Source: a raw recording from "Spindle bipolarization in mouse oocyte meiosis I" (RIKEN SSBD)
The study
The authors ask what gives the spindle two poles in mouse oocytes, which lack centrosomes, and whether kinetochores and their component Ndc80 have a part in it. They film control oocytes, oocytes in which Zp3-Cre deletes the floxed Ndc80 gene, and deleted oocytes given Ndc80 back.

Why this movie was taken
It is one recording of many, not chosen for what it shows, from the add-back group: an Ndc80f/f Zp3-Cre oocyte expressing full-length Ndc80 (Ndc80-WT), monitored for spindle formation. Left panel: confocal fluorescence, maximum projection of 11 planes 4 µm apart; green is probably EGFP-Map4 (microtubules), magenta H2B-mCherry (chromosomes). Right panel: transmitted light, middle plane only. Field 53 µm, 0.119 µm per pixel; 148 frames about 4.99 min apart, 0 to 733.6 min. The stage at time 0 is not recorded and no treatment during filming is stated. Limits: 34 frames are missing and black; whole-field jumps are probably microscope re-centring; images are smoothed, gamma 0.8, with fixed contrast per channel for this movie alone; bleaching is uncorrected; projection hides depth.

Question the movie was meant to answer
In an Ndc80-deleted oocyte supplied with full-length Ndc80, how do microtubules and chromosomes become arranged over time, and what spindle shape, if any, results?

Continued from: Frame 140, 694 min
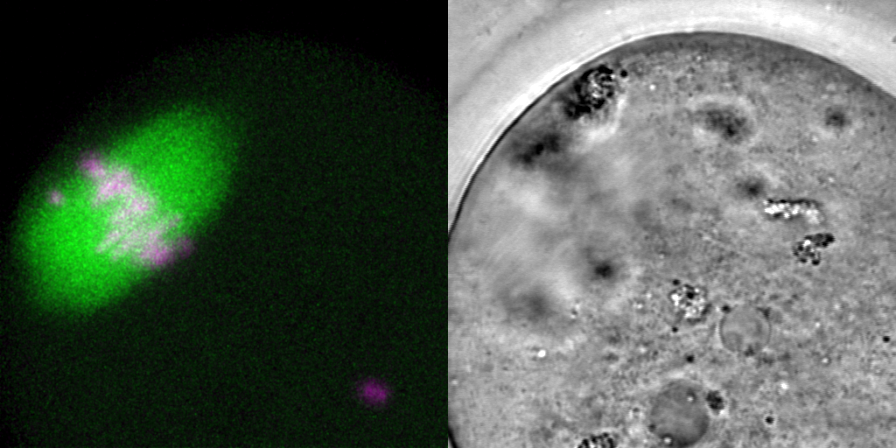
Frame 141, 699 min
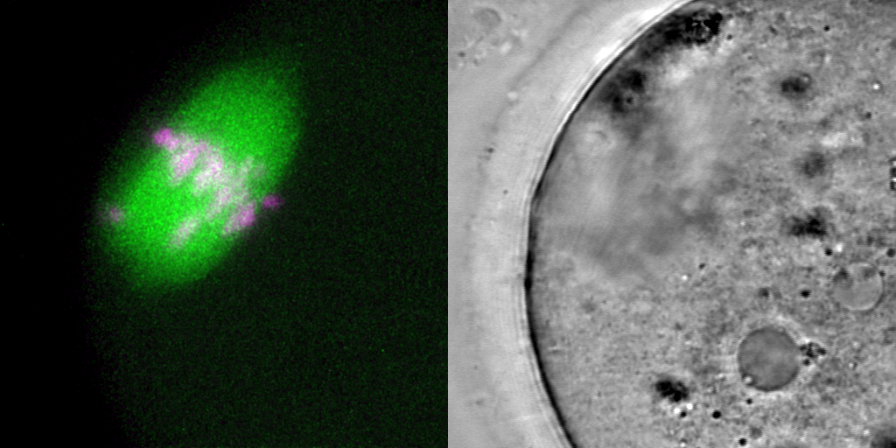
The oocyte stays in metaphase-like meiosis I, and chromosomes in one spindle half move poleward again rather than settling in the band. The small body on the cortical flank goes from about 6 to 11 µm from the band's cortical end, roughly 1 µm/min along the axis. It heads for the pole opposite the half from which a flank chromosome congressed earlier, so this is not a simple reversal of that approach: either that chromosome has crossed the midzone or another has left the band. Its speed suggests poleward transport, probably by dynein or a one-sided attachment.

In the same half, an axial streak about 5 µm long now lies apart, some 7 µm from the band's centre, where one only projected at 694 min. If it is the same bivalent, its recentring was only temporary. Its stretched form suggests tension from both sides but unequal pulling, as restored Ndc80 could permit; spindle roll could help expose it.

The other bivalents remain parallel streaks in one band, not two anaphase sets. The spindle keeps both poles at about 30 µm long. The distant chromosome has left the field, so its state is unknown.

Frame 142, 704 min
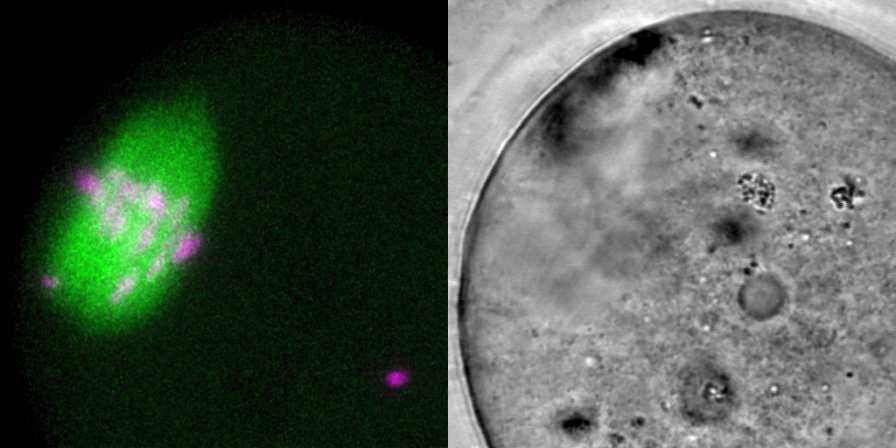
The oocyte's meiosis I spindle keeps its two poles but loosens its chromosome alignment further, without dividing. The stray body on the cortical flank continues poleward, from about 11 to 12.5 µm from the band's cortical end. Its slower advance along the spindle edge fits lateral transport or one-sided attachment, with no sign yet of recapture.

In the same half, the detached streak remains stretched along the axis and a second, parallel one becomes distinct beside it. Chromatin in the band now spans about 15 µm axially, up from 13. No gap separates two complete sets, so unequal kinetochore pulling on bivalents remains likelier than anaphase, though a roughly 10° turn of the spindle, perhaps with roll, could expose some of this. The small inner-edge body is no longer separate from the mass there, perhaps through overlap.

The distant chromosome is back in view about 36–37 µm away, compact and without visible EGFP-Map4. Its persistence shows that bipolarity with restored Ndc80 did not guarantee capture of every chromosome.

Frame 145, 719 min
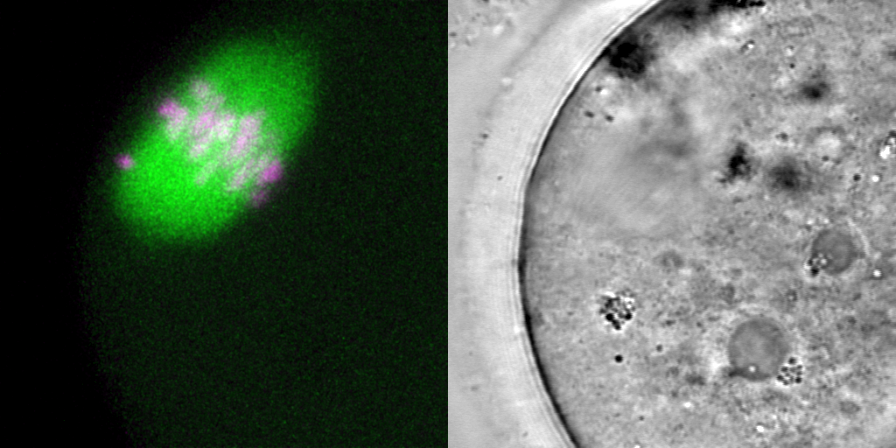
The oocyte stays in metaphase-like meiosis I and pulls its loosened chromosomes back together, reversing the drift seen up to 704 min. The stray body on the cortical flank drops from about 12.5 to 8.5 µm from the band's cortical end by 709 min, then stalls at about 8 µm. A quick move followed by a stop suggests a change in microtubule attachment or motor pulling rather than steady congression.

In the same half, the two detached axial streaks draw closer through 709–714 min and largely merge with the band by 719 min, as chromatin's axial spread falls from about 15 to 11 µm. This recovery argues further against anaphase and fits recentring through kinetochores with restored Ndc80. A small body is again distinct at the inner edge from 714 min, so alignment remains incomplete.

The spindle turns slightly, so roll may exaggerate these shifts, but both poles persist. The distant chromosome stays about 35–37 µm away until 714 min, then leaves the field.

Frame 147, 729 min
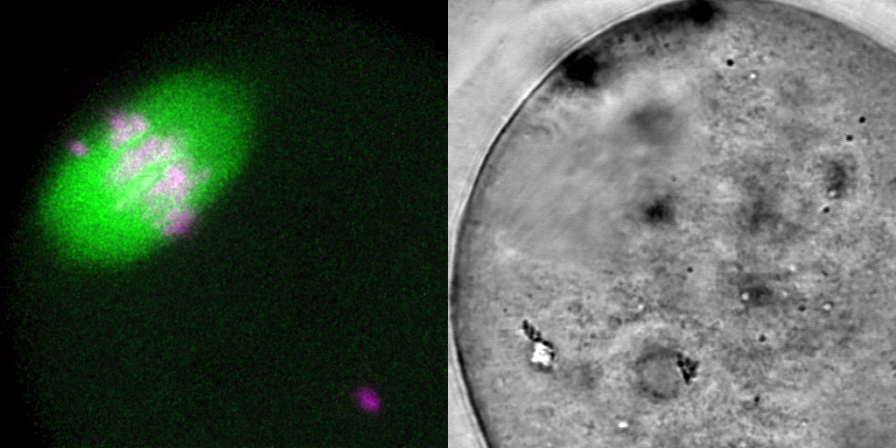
The oocyte remains in metaphase-like meiosis I and continues pulling chromosomes toward the midzone, without entering anaphase. The stray body on the cortical flank moves from about 8 to 6 µm from the band's cortical end, so its stall at 719 min was brief. The small inner-edge body is no longer distinct from its larger neighbour, probably through late congression, although a roughly 10° spindle turn, perhaps with roll, could overlap them.

The band spans about 10 µm axially and has opened into clusters side by side, with axial EGFP-Map4 fibres visible between them. These gaps run along the spindle axis, so they separate neighbouring bivalents rather than two anaphase sets. The fibres are probably bundled microtubules, either kinetochore fibres or interpolar bundles. Their order fits rescue by Ndc80, but attachments are not resolved.

The spindle keeps both poles, about 29–30 µm apart, probably foreshortened slightly by tilt. Its outer flank near one pole lies only about 3 µm from the cortex, much as at 694 min, so this is not a new advance. The distant chromosome reappears about 38 µm away, still without visible microtubules.

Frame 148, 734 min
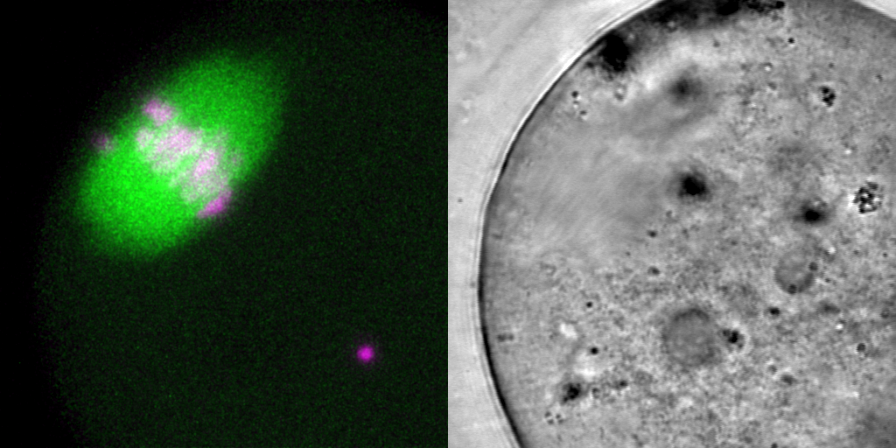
The oocyte ends the recording in metaphase-like meiosis I, with a stable bipolar spindle and no anaphase or polar body about 715 min after envelope breakdown. The gaps between bivalent clusters partly close, leaving mainly one axial EGFP-Map4 bundle, while the band stays about 9–10 µm wide. Its innermost chromosome is drawn out along the spindle's flank. These changes fit continued kinetochore pulling, though slight roll could overlap neighbours.

The stray on the cortical flank does not continue its approach: it dims and lies about 7.5 µm from the band's end. The distant chromosome appears about 32 rather than 38 µm away, compact and bright but without visible microtubules. One step of some 6 µm with no link to the spindle is more likely cytoplasmic flow or rotation in depth than capture.

Bipolarity and a midzone band fit rescue by restored Ndc80, but one cell without controls cannot prove it. Misalignment could contribute to the delay through checkpoint signalling, but in other oocyte work a few misaligned chromosomes rarely block division (PMC3898714); expression level or imaging stress might also contribute.

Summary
A mouse oocyte has no centrosomes, so it builds its meiosis I spindle from microtubules organized around chromosomes. Motors and crosslinkers probably sort these into two poles, while kinetochores align paired homologues (bivalents). At 0 min this oocyte was in prophase. By 20 min its nuclear envelope had broken down and its chromatin was condensing. A microtubule ball surrounded the chromosomes by 95 min, most of them at its rim, and filled out until 190 min. The ring of chromosomes became an oblique band by 284 min. The array then lengthened and narrowed, giving a bipolar spindle by 349–379 min, about 31 by 17 µm, which persisted to 734 min. It neared the cortex by 504–519 min and mostly stayed alongside. Bivalents repeatedly stretched, slipped and regathered at the midzone, probably under opposing kinetochore pulls. Some chromosomes strayed, including one that drifted far from the spindle after 544 min, and neither anaphase nor polar body extrusion was seen.

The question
The movie answers the descriptive question clearly for this oocyte. Microtubules pass from sparse foci (0 min) to a round array (95–190 min), then a bipolar barrel with broad, tapered ends. Chromosomes go from a rim or ring to a midzone band, as the 379, 474, 639 and 734 min frames show. Exactly when bipolarity begins is less certain, because tilting probably contributed to the change between 240 and 329 min.

The movie only partly bears on Ndc80's role. Sibling recordings help: a control oocyte had a bipolar spindle by about 300 min, only slightly earlier than here. Two Ndc80-deleted oocytes kept irregular arrays to at least 420 min and elongated a spindle only at about 540–620 min, still with scattered chromosomes. Timely bipolarity and a midzone band therefore fit rescue, and other work shows Ndc80 promoting bipolarity through PRC1 (PMC12214816). Rescue looks incomplete, since alignment never settled, and a few cells cannot measure it; kinetochore attachments are not resolved.

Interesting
1. A compact H2B-mCherry body lies 32–40 µm from the spindle in repeated sightings from 644 min, without visible EGFP-Map4. An outlier can be followed drifting away, to 20 µm from the spindle edge at 564 min, before a gap of 80 min. If it is the same one, chromatin alone may be insufficient for detectable microtubule assembly there. Confidence is moderate because of the gap. Continuous whole-oocyte imaging with DNA and kinetochore markers would identify it; a Ran-GTP sensor would test local signalling.

2. Anaphase is absent about 715 min after envelope breakdown, whereas the control oocyte separated its chromosomes at about 508 min of its recording and formed a polar body soon after. Unaligned chromosomes may sustain the checkpoint, although a few seldom do so in mouse oocytes (PMC3898714); Ndc80 expression or imaging stress may also delay division. The absence is clear; its cause is uncertain. Mad2 imaging, Mps1 inhibition, Ndc80 dose measurements and unilluminated siblings would help separate these.

3. A chromosome on the cortical flank approaches the band from one spindle half (639–674 min); one then moves toward the opposite pole (694–704 min) and partly returns (709–729 min). Either one laterally attached chromosome crossed the midzone, switching between opposing motors, or a second left the band. Confidence is low to moderate, because identity is uncertain and spindle roll can mimic movement. Faster 3D kinetochore tracking with acute dynein or CENP-E inhibition would test this.

